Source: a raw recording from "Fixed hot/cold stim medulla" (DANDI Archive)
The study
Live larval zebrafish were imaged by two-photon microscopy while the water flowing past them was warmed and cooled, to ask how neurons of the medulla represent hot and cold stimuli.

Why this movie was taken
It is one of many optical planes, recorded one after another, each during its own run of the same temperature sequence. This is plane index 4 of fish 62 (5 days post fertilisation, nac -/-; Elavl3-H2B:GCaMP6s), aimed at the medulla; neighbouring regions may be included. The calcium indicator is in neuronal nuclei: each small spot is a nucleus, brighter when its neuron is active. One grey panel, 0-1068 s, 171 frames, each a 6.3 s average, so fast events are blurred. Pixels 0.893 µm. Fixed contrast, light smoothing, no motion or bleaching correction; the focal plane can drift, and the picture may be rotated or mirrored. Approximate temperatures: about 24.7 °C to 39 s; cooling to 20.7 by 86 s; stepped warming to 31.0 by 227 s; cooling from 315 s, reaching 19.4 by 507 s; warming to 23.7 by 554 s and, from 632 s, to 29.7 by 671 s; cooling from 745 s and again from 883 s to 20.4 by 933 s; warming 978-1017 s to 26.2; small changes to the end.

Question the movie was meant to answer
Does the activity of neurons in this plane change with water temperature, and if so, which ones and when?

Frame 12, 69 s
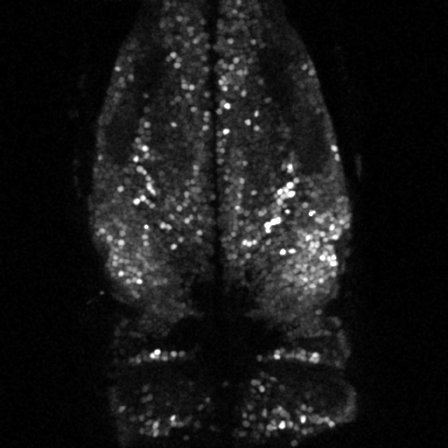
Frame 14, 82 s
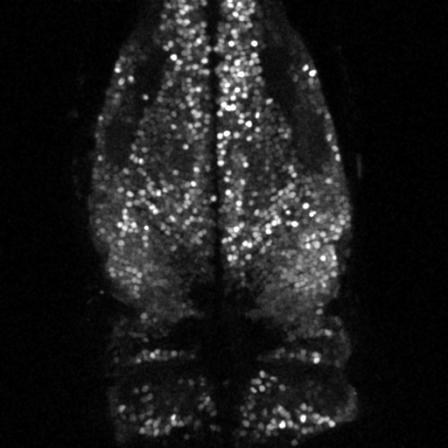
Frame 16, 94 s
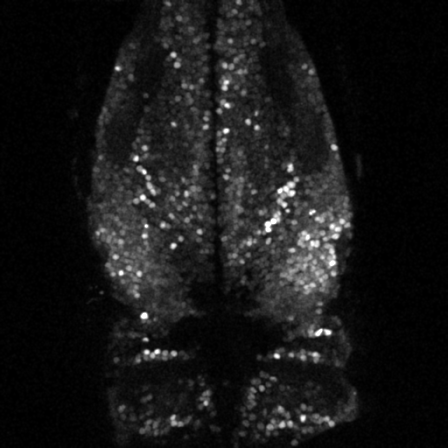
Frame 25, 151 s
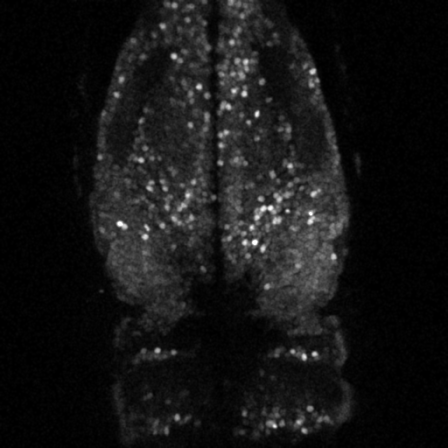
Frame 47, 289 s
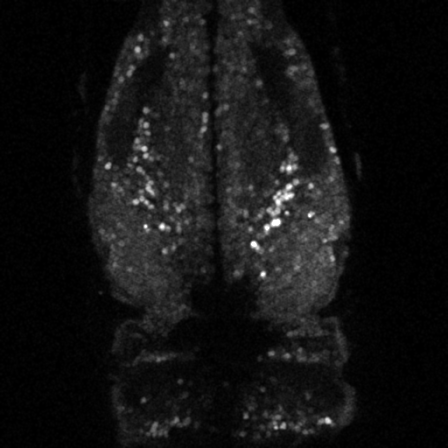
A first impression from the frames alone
Granule-field activity depends on thermal history: bright near 25.5 °C after cooling from heat, dim near 25-26 °C after warming from cold. Seen: at 854-880 s, after cooling from about 30 °C, the field beside the stronger chain is bright in a nearly steady plane. At 1005-1018 s, after warming from about 20 °C to a similar temperature, both fields are dim although the chain is in view. At 25 s (24.7 °C, before any stimulus) they are also fairly quiet, yet moderately bright at 628 s at the same temperature. Inference: the cells may signal temperature relative to a recent, adapted level, a hysteresis that the 'cold level' reading in the notes does not capture. Activity at 176 s near 28 °C during warming fits neither account.

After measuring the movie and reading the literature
Cold-tuned nuclei show little lasting thermal memory
In one fish larva, most measured nuclei in two side fields of the hindbrain brighten as the water gets colder, and they are about as bright at a steady 25 °C whether the water had come from hot or from cold, being clearly dimmer only while it is warming quickly.

What could not be tested comes first. The decisive experiment, holding about 25 °C from above and from below in random order with the focal plane fixed, is not in these data. Nucleus-level fits are also partly against a pure level code (below).

Two dense lateral fields of small nuclei, presumed cerebellar granule cells, are cold-driven: 81 of 105 nuclei correlate with temperature below -0.3 and 3 above +0.3; 67 of 105 pass a circular-shift test. Current temperature alone explains 84% of variance in each field mean.

The first reader proposed that at about 25 °C the cells remember how they got there. The pair of moments behind this is real on the right and very weak on the left: 0.204 against 0.169, and 0.138 against 0.133; 75 of 105 nuclei agree. But the right field was equally bright before any stimulus, and the movie holds a counter-test. From 566 to 628 s the water stood near 24.4 °C after warming from 19.4 °C. Dimness should follow if arrival from cold mattered. Instead only 56 of 105 nuclei were brighter after cooling than in this hold, while 82 of 105 were dimmer on the later warming ramp than in the hold. The two lowest of seven visits to this temperature are fast warming ramps.

The right field's rate term (partial r -0.24, p 0.013) disappears when those two ramps are removed (p 0.26); an 80 s reference weakens but stays (p 0.029), then falls to p 0.13 without any fast warming. So the history effect hangs on a few frames.

Measurements against my reading: 31 of 52 right and 20 of 53 left nuclei fit better with an 80 s reference; plane covariates strengthen the history terms on both sides; 6 of 10 fields in other movies carry a negative 80 s term; and 634-641 s is warming fairly fast yet not very dim, which also speaks against a simple rate rule.

Could processing have made it? Averaging 6.3 s cannot create the sign, but ramp windows hold only 2-3 frames and interpolated temperature is approximate. There is no projection; a single plane drifts with temperature, and the key windows are not well matched, so drift may contribute. Indicator decay would act oppositely. Excerpting is not an issue: almost the whole run is shown.

Across five other movies the 25 °C contrast repeats on both sides in none. Seen: cold-level tuning and dimming on fast warming. Untested: cause, mechanism, cell identity. The nearest paper opened, PMC9358291, already describes cold-level activity with suppression on warming in fly sensory neurons; only the place is new here. No source paper was found, and the record gives no result.

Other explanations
1. Adapted reference or lasting hysteresis, about 0.12. For: right-field pair, 80 s term, 31 of 52 right nuclei gain from it, fish 88. Against: the 566-628 s hold (56 of 105 nuclei); no 25 °C repeat; field-level 300 s term not significant before plane covariates (p 0.099 right, 0.89 left).
2. Focal-plane shift during warming, about 0.15. For: plane follows temperature and the key windows are poorly matched. Against: frames 101-102 match both windows' planes at 0.60-0.79 and are bright (0.207 right); terms remain with plane covariates, which may also absorb activity.
3. Bleaching or late decline, about 0.05 as sole cause. For: 1037-1062 s is low (0.90 right, 0.88 left). Against: 151 s is as dim as 1005 s, and cold at 962 s still gives 0.313.
4. Indicator decay or thermal lag: predicts brighter, not dimmer, nuclei on warming; lagged fits are worse. Unlikely as cause.
5. Movement or brain state: global brightenings occur; no behaviour channel, so not excluded.

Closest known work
PMC9358291 (opened by passages), the nearest: Drosophila larval cold-sensing class III neurons. Same: steady activity tracks cold level; activity is augmented on cooling and suppressed on warming. Differs: insect sensory neurons, spiking, down to 10 °C, and slow -0.1 °C/s cooling gave no distinct peak. Left as new: only that cold-level tuning with warming-related dimming is seen in a presumed cerebellar field of one larval zebrafish; the coding form is not new.
Not opened, abstracts only: PMC10624821, fly second-order neurons with ON transients; PMC4843090, insect cooling-excited receptors; PMC11255392 and PMC5701187, granule-cell imaging in larval zebrafish with visual stimuli.
No open paper found on temperature hysteresis in zebrafish cerebellum.

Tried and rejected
Pure lags of 6, 13 and 20 s: worse. Adapted reference without level: worse, approaching the level model only with very long constants. Linear time as bleaching: small gain. Plane templates and PCs: useful but may remove activity. Chains as bleaching reference: rejected, they change with global events and depth. Rate term as a general cooling-warming code: rejected, it depends on the warming ramps. The rec_16127211 flash at about 410-470 s was left out of its fit; with it in, its cold early/late ratio is uninformative.

